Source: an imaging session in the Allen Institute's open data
# Seen in time, answered late or not at all: V1 and LM in a mouse that scored at chance

By its score, this mouse saw nothing. It had been trained to lick when a picture changed, and on this day it licked in time for 13% of real changes and 12% of sham ones. Yet activity in its visual cortex identified the new picture on 201 of the 202 changes it missed, and its body often began to react within about a fifth of a second. When it did, getting from a run to a lick took about a second, and the reward window closed first.

The cortex held a second surprise. Strongly selective cells near the surface of primary visual cortex looked erratic, answering their favourite picture for a few seconds and then ignoring it. They were in fact very precise: they responded only while the eye pointed a particular way. Many deeper cells in the next visual area kept responding wherever it pointed.

## The circuit and the experiment

Primary visual cortex (V1) receives the retinal image through the thalamus. The neighbouring lateromedial area (LM) is one of its main targets and an early step in the pathway thought to recognise objects. Two-photon imaging followed 854 excitatory neurons in both areas at once, about 11 times a second, using the calcium indicator GCaMP6f. V1 contributed 501 cells at depths of 77, 165, 273 and 381 µm. LM contributed 353 at 75, 169 and 259 µm ("deep LM"). "Events" below are calcium transients, which mostly reflect bursts and miss many single spikes.

The mouse, a five-month-old male, was head-fixed on a wheel. For an hour, one of eight photographs flashed for 0.25 s every 0.75 s, with grey in between, and occasionally gave way to another. A lick 0.15 to 0.75 s after a change earned water, and a premature lick postponed the change. On 34 sham trials the picture stayed the same. About 4% of flashes were skipped. The pictures were thoroughly familiar from 31 earlier sessions. Five minutes of grey screen came before and after the task, and a repeated 30-second film came last. All numbers come from this one session; results from other work are marked as such.

## The cortex reports changes that the tongue misses

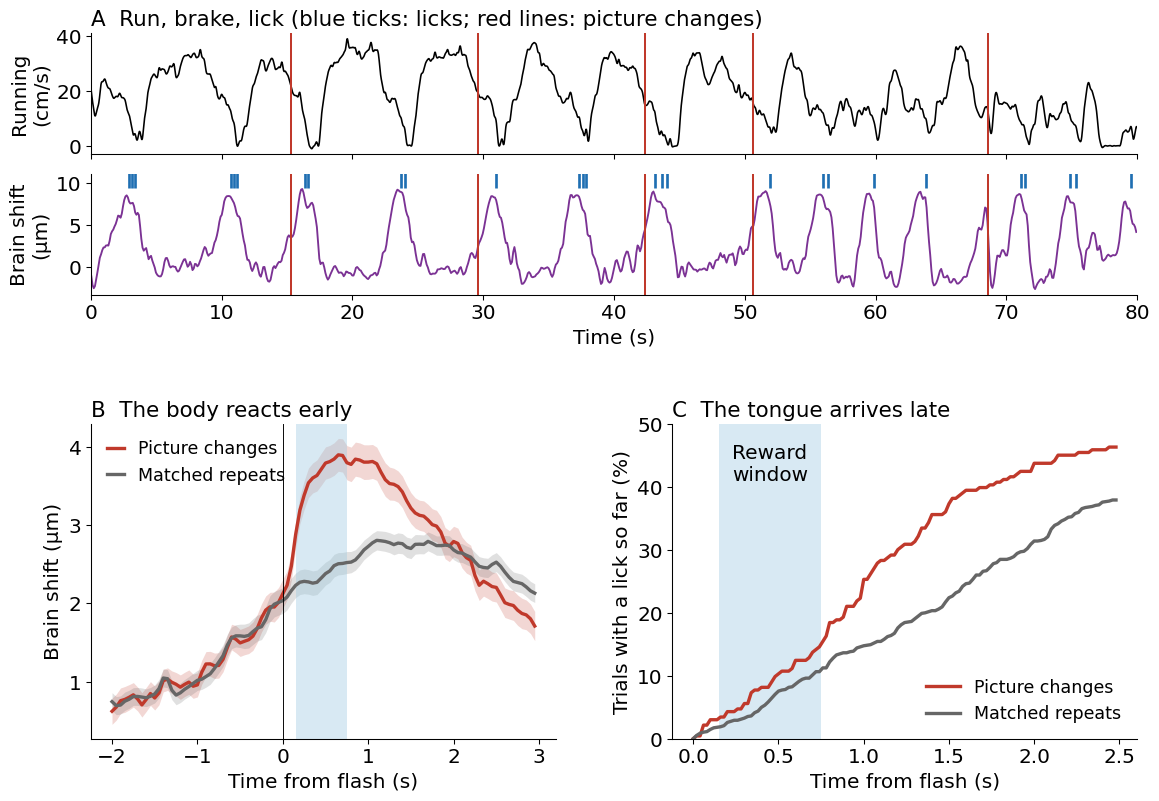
The mouse ran for 83% of the task, in a repeating routine of run, brake, lick and run again (panel A). Bouts of licking came a median 8.3 s apart and were not locked to the flashes. The routine did not need pictures: it produced five bouts a minute during the task and five a minute in front of a blank screen.

Movement of the brain betrayed the preparation for a lick. A median 1.3 s before a self-started lick, the tissue began to slide sideways under the microscope, reaching about 6 µm at the moment of contact. This shift is mechanical, probably caused by a change of posture or jaw position, and it shows an action beginning long before the spout registers it.

Changes of picture could set off this preparation. The fair comparison is with repeated flashes that caught the mouse at the same point of its routine, with similar speed, shift and time since the last lick. The shift after a change pulled away from that comparison at about 0.15 s (panel B), and extra braking followed by 0.25 s. When the mouse was not already preparing, 43% of changes drew a shift, against 19% of repeats. Two thirds of those reactions ended in a lick, but at a median of 1.2 s. Within the reward window, first licks were barely more common after changes than after matched repeats (12% against 9%). In the following 0.75 s they were twice as common (22% against 11%; panel C).

The rewards were therefore mostly luck. Of the 31 hits, 26 came when preparation was under way before the picture changed. In that state the mouse licked in time for 30% of changes, and for 29% of plain repeats.

The visual cells were ready well ahead of the tongue. On missed trials, activity up to 0.15 s after the change already identified the new picture 92% of the time, and the full response did so on all but one. The most reliable cells responded equally on hits and misses, although so few hits could conceal a difference of a quarter. Nor did the size of the cortical response convincingly predict whether the body reacted, once the identity of the picture was allowed for.

The failure thus probably lay downstream of V1 and LM. Slow movement is not the whole explanation, since 54% of changes drew no lick even within 2.5 s, and more than half of those that found the mouse unprepared drew no visible reaction. A plausible guess is that a self-paced habit had taken charge of licking, and that vision could only bring the next cycle forward.

## Eight cells can name the eight pictures

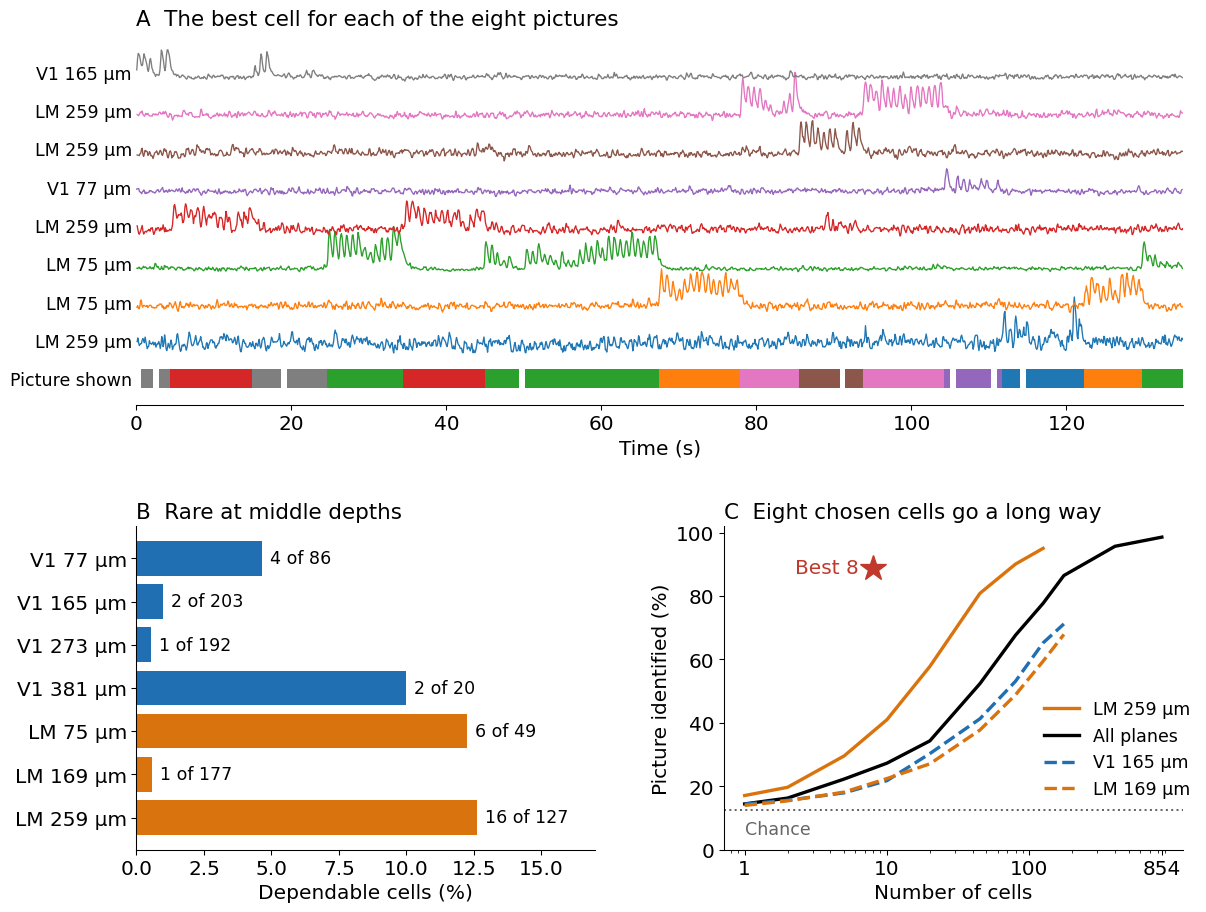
About half the cells (410, or 48%) had a reproducible pattern of activity tied to the pictures. Many were both choosy and sporadic. In about half of them no second picture reached half the peak response to the best, and the median cell produced a detectable event on only 7% of flashes of its favourite. About 3% of all cells had an event in any one flash cycle.

A small minority behaved quite differently. Thirty-two cells (3.7%) were dependable, meaning that their fluorescence after a flash of the preferred picture outdid that after any other more than nine times in ten. The best of them pulsed flash after flash while their picture was showing and fell quiet when it left (panel A). All 32 had the same preference in both halves of the hour.

Eight such cells, one per picture, identified 89% of flashes that had played no part in choosing them, where chance is 12.5%. They did as well on a picture's first flash, when lingering calcium could not help. Twenty-four reached 98%, nearly matching the 99% of all 854. Cells drawn at random were far less efficient: 175 reached 86% and 400 reached 96% (panel C). Other work has likewise found natural images to be carried by a few highly responsive V1 cells (Yoshida and Ohki, 2020).

What stands out here is where these cells lay (panel B). The three well-populated planes at middle depths held 572 cells and only four dependable ones. The two shallowest planes held ten among 135, and the deepest LM plane held 16 among 127. Forty-five random cells from deep LM identified 81% of flashes, against 38 to 43% for the same number from a middle plane.

The middle planes were not simply hard to see. Their measurement noise was similar, and their event rate rose 2.4-fold during the film. Across all planes, 40% of the cells that ignored the eight pictures responded reproducibly to the film, almost the same share as among cells that did respond to them (44%). Many quiet cells had evidently not been shown what they like. Deep LM also carried the most information per cell about the film, so its advantage is not special to the trained pictures.

Deep LM cells had larger bodies than those above them (about 15.5 against 12.4 µm across) and over three times the mean event rate. They may be upper layer 5 pyramidal cells, which are known to fire more readily and pool more inputs, although the recorded depth is shallow for that layer. Sparse labelling or detection in the shallowest planes and in deepest V1 could also have favoured their most active cells.

## Upper V1 depends on where the eye points; deep LM much less so

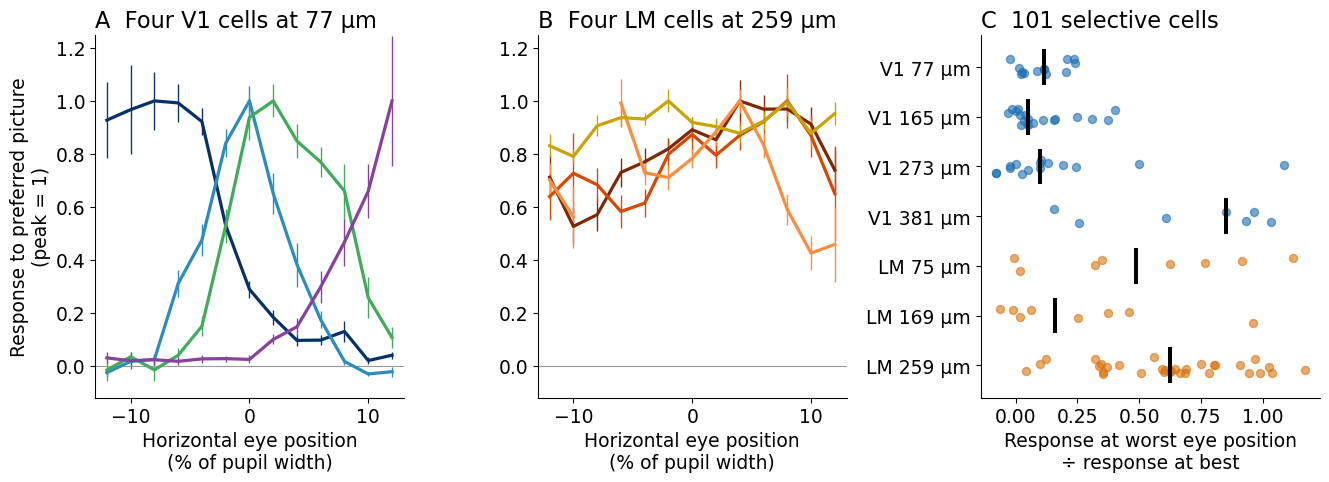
The eye jumped about a dozen times a minute and held each new position for seconds. Its usual horizontal range was roughly a quarter of the pupil's width. In other work, such jumps in head-fixed mice accompany attempted head movements (Zahler and colleagues, 2021). Each one places the same photograph on a different part of the retina.

For selective cells in upper V1, that was enough to switch the response on or off. Panel A shows four clear examples, each with its own preferred eye position. The narrowest responded strongly over only about a third of the eye's usual range. Panel B shows four of the steadiest LM cells, and panel C all 101 cells whose preferred picture, at their best eye position, outdid the others at least eight times in ten.

In the two upper V1 planes, the median cell kept just 7% of its best response when the eye was in the least favourable fifth of its positions. V1 at 273 µm was similar (10%), whereas deep LM kept 63%. Upper LM lay in between (34%) and varied too widely to be firmly separated from V1. The response fell below a quarter in 28 of 31 upper V1 cells, 6 of 16 upper LM cells and only 3 of 32 deep LM cells. Deepest V1 was also tolerant (85%, from seven cells), so layer may matter as much as area.

Arousal does not account for this. Running, pupil size, brain shift and time in the session together explained a median 2% of the flash-to-flash variance in the upper V1 cells. Eye position explained a further 36%, and 47% in the shallowest plane, against 18% in upper LM and 4% in deep LM. Preferred positions were spread over the whole range, which a general change in excitability would not produce. When the eye jumped during a run of one picture, the responses of all 31 upper V1 cells tended to move in the direction that their eye-position tuning predicted.

The likely mechanism is ordinary receptive-field geometry. A V1 cell that needs a particular edge in a small patch of retina loses it when the eye moves. LM cells are known to have larger receptive fields, and a cell that pools inputs with slightly different positions would keep its preference through the jump. This is the classic proposal for how vision becomes tolerant of position. The two imaged patches may also have viewed parts of the pictures with different amounts of fine detail.

Much of what would pass for noise in these V1 cells was therefore signal. Counting only flashes at each cell's best eye position tripled the dependable cells in the shallowest V1 plane, from four to 12. The total for the middle planes rose from four to 15, still under 3% of their cells.

## Adaptation marks the first flash and then stops

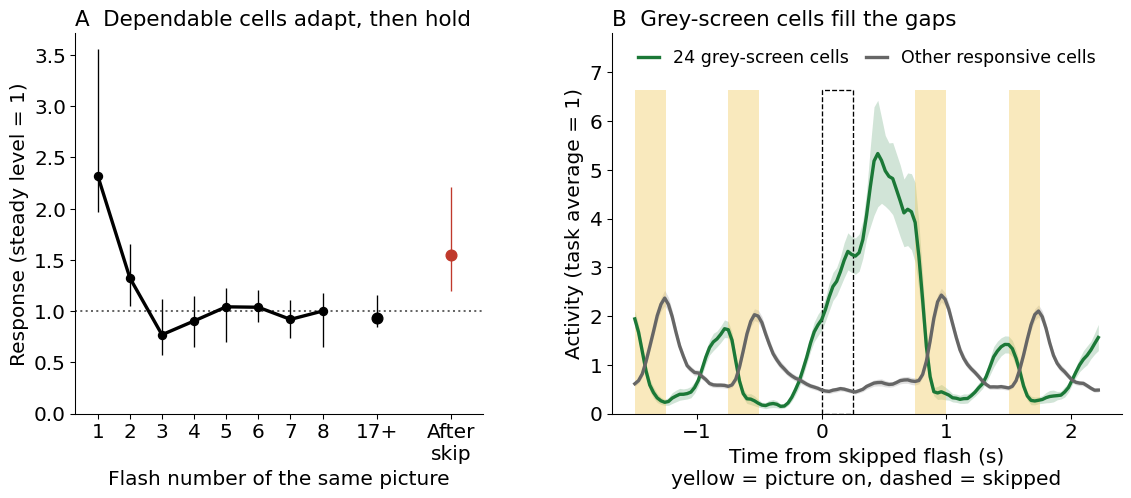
Judged by events, all 32 dependable cells responded more strongly when their picture first appeared than when it repeated. The median first response was 2.3 times the steady level and the second 1.3 times (panel A; bars span the middle half of the cells). The size depends on the measure: in fluorescence, the first response was 1.6 times the steady level. From about the third flash there was no further decline. Beyond the sixteenth flash, responses still stood at 94% of the steady level. The same cells thus signal both that something is new and, for as long as it stays, what it is.

One skipped flash, which lengthened the grey from 0.5 to 1.25 s, lifted the next response to 1.5 times the steady level. Much of the adaptation therefore wears off in about a second. The boost at a change was uneven across depth. It was about twofold in the shallowest and deepest planes of both areas, and only 1.25-fold in V1 at 165 µm.

Firing did not hold the picture for long. During a skipped flash, new events identified the preceding picture on 28% of trials in the first half of the empty interval and 15% in the second, which is no better than chance. Yet the next response was still partly adapted. This fits a memory kept in depressed synapses or in cell excitability, as modelling of this task has proposed (Hu and colleagues, 2021), although weak sustained firing could have escaped detection.

## A few cells fire when the pictures are absent

Twenty-four cells (2.8%) did the opposite of the rest (panel B above). Each flash pushed them down to about a quarter of their average activity. They recovered through the grey, and when a flash was skipped they went on rising, to a median 3.3 times their average across the empty interval. The next picture silenced them again. Ten lay in deep LM, where they made up 8% of cells, against 2% elsewhere, though higher event rates aid detection there. Running left the group's median unchanged but mattered greatly to single cells. Three in deep LM filled the gap at least ten times more strongly during running than near standstill, while a few others preferred stillness.

These cells could be mistaken for detectors of a broken expectation, but their rise began before the missing flash was due. Eighteen of the 24 were also more active during the five minutes of grey after the task than during the task, while the typical cell lost 30% of its activity. The simplest account is that pictures inhibit them and grey releases them. Their activity in a skipped interval exceeded their level in prolonged grey, which suggests some rebound as well.

Electrical recordings in this task also find that visual cortical cells ramp straight through omissions, and that suppressed cells are commoner in deep layers (Nitzan and Buzsáki, 2025). VIP inhibitory neurons show a similar ramp with familiar pictures (Garrett and colleagues, 2020). Whether the two groups are connected cannot be told from this recording.

## Before a lick, the cortex follows the body

In the second before 188 licking bouts that followed no recent change, events increased in 22 cells and decreased in 11, where chance would give about four of each. These cells were scattered over both areas, and the population mean hardly moved. Activity then dropped by a quarter in the second after the lick, while the mouse stood nearly still.

Events in the last moments before contact distinguished a coming lick from other times with a score of 0.80, on a scale where 0.5 is chance and 1 is perfect. A second earlier the score was 0.63. The body did better at both times: running, brain shift and pupil together scored 0.95 and 0.83, and the cells added nothing to them. Cells that brightened before licks in the task also did so, about half as much, before licks at a grey screen.

The activity before a lick thus gives no evidence of a decision forming in visual cortex. It more probably reflects braking and posture, and perhaps some residual tissue movement. Locomotion is known to raise visual gain, and here responses were 1.5 times larger in V1 and 1.3 times larger in LM during running than near standstill. Events in deep LM alone tracked running speed with a correlation of 0.60, close to the 0.68 of the whole population, while no other plane exceeded 0.38. In fluorescence its lead was much smaller.

## Neighbours have little in common

Position within a plane said almost nothing about what a cell preferred. Responsive cells less than 60 µm apart shared a favourite picture only slightly more often than cells over 150 µm apart (16% against 14%). Cells lying above one another in different planes were no more alike than offset ones, so there was no sign of columns.

Flash-to-flash fluctuations were nearly independent too, with an average correlation of about 0.005 for both near and far pairs. The exception was cells within 20 µm of each other (0.04), whose light probably mixes. Dependable cells that preferred the same picture were more closely coupled, at about 0.05, against zero for those with different preferences. Beyond touching distance, shared preference mattered more than proximity, as expected from the intermingled layout known in mouse visual cortex. Common input or a common dependence on eye position could produce this coupling as easily as direct connections.

## What the session adds up to

In this mouse, a few dozen cells carried an almost faultless account of the screen whether or not the animal used it. The selective cells of upper V1 tied that account to the exact position of the eye, while many in deep LM, and a few in deepest V1, held it steady across eye movements. That these cells gain their steadiness by pooling inputs is a reasonable guess, but one patch of each area in one animal cannot establish it. The session does show that a chance score can conceal both an intact cortical signal and a body that has already started to answer.

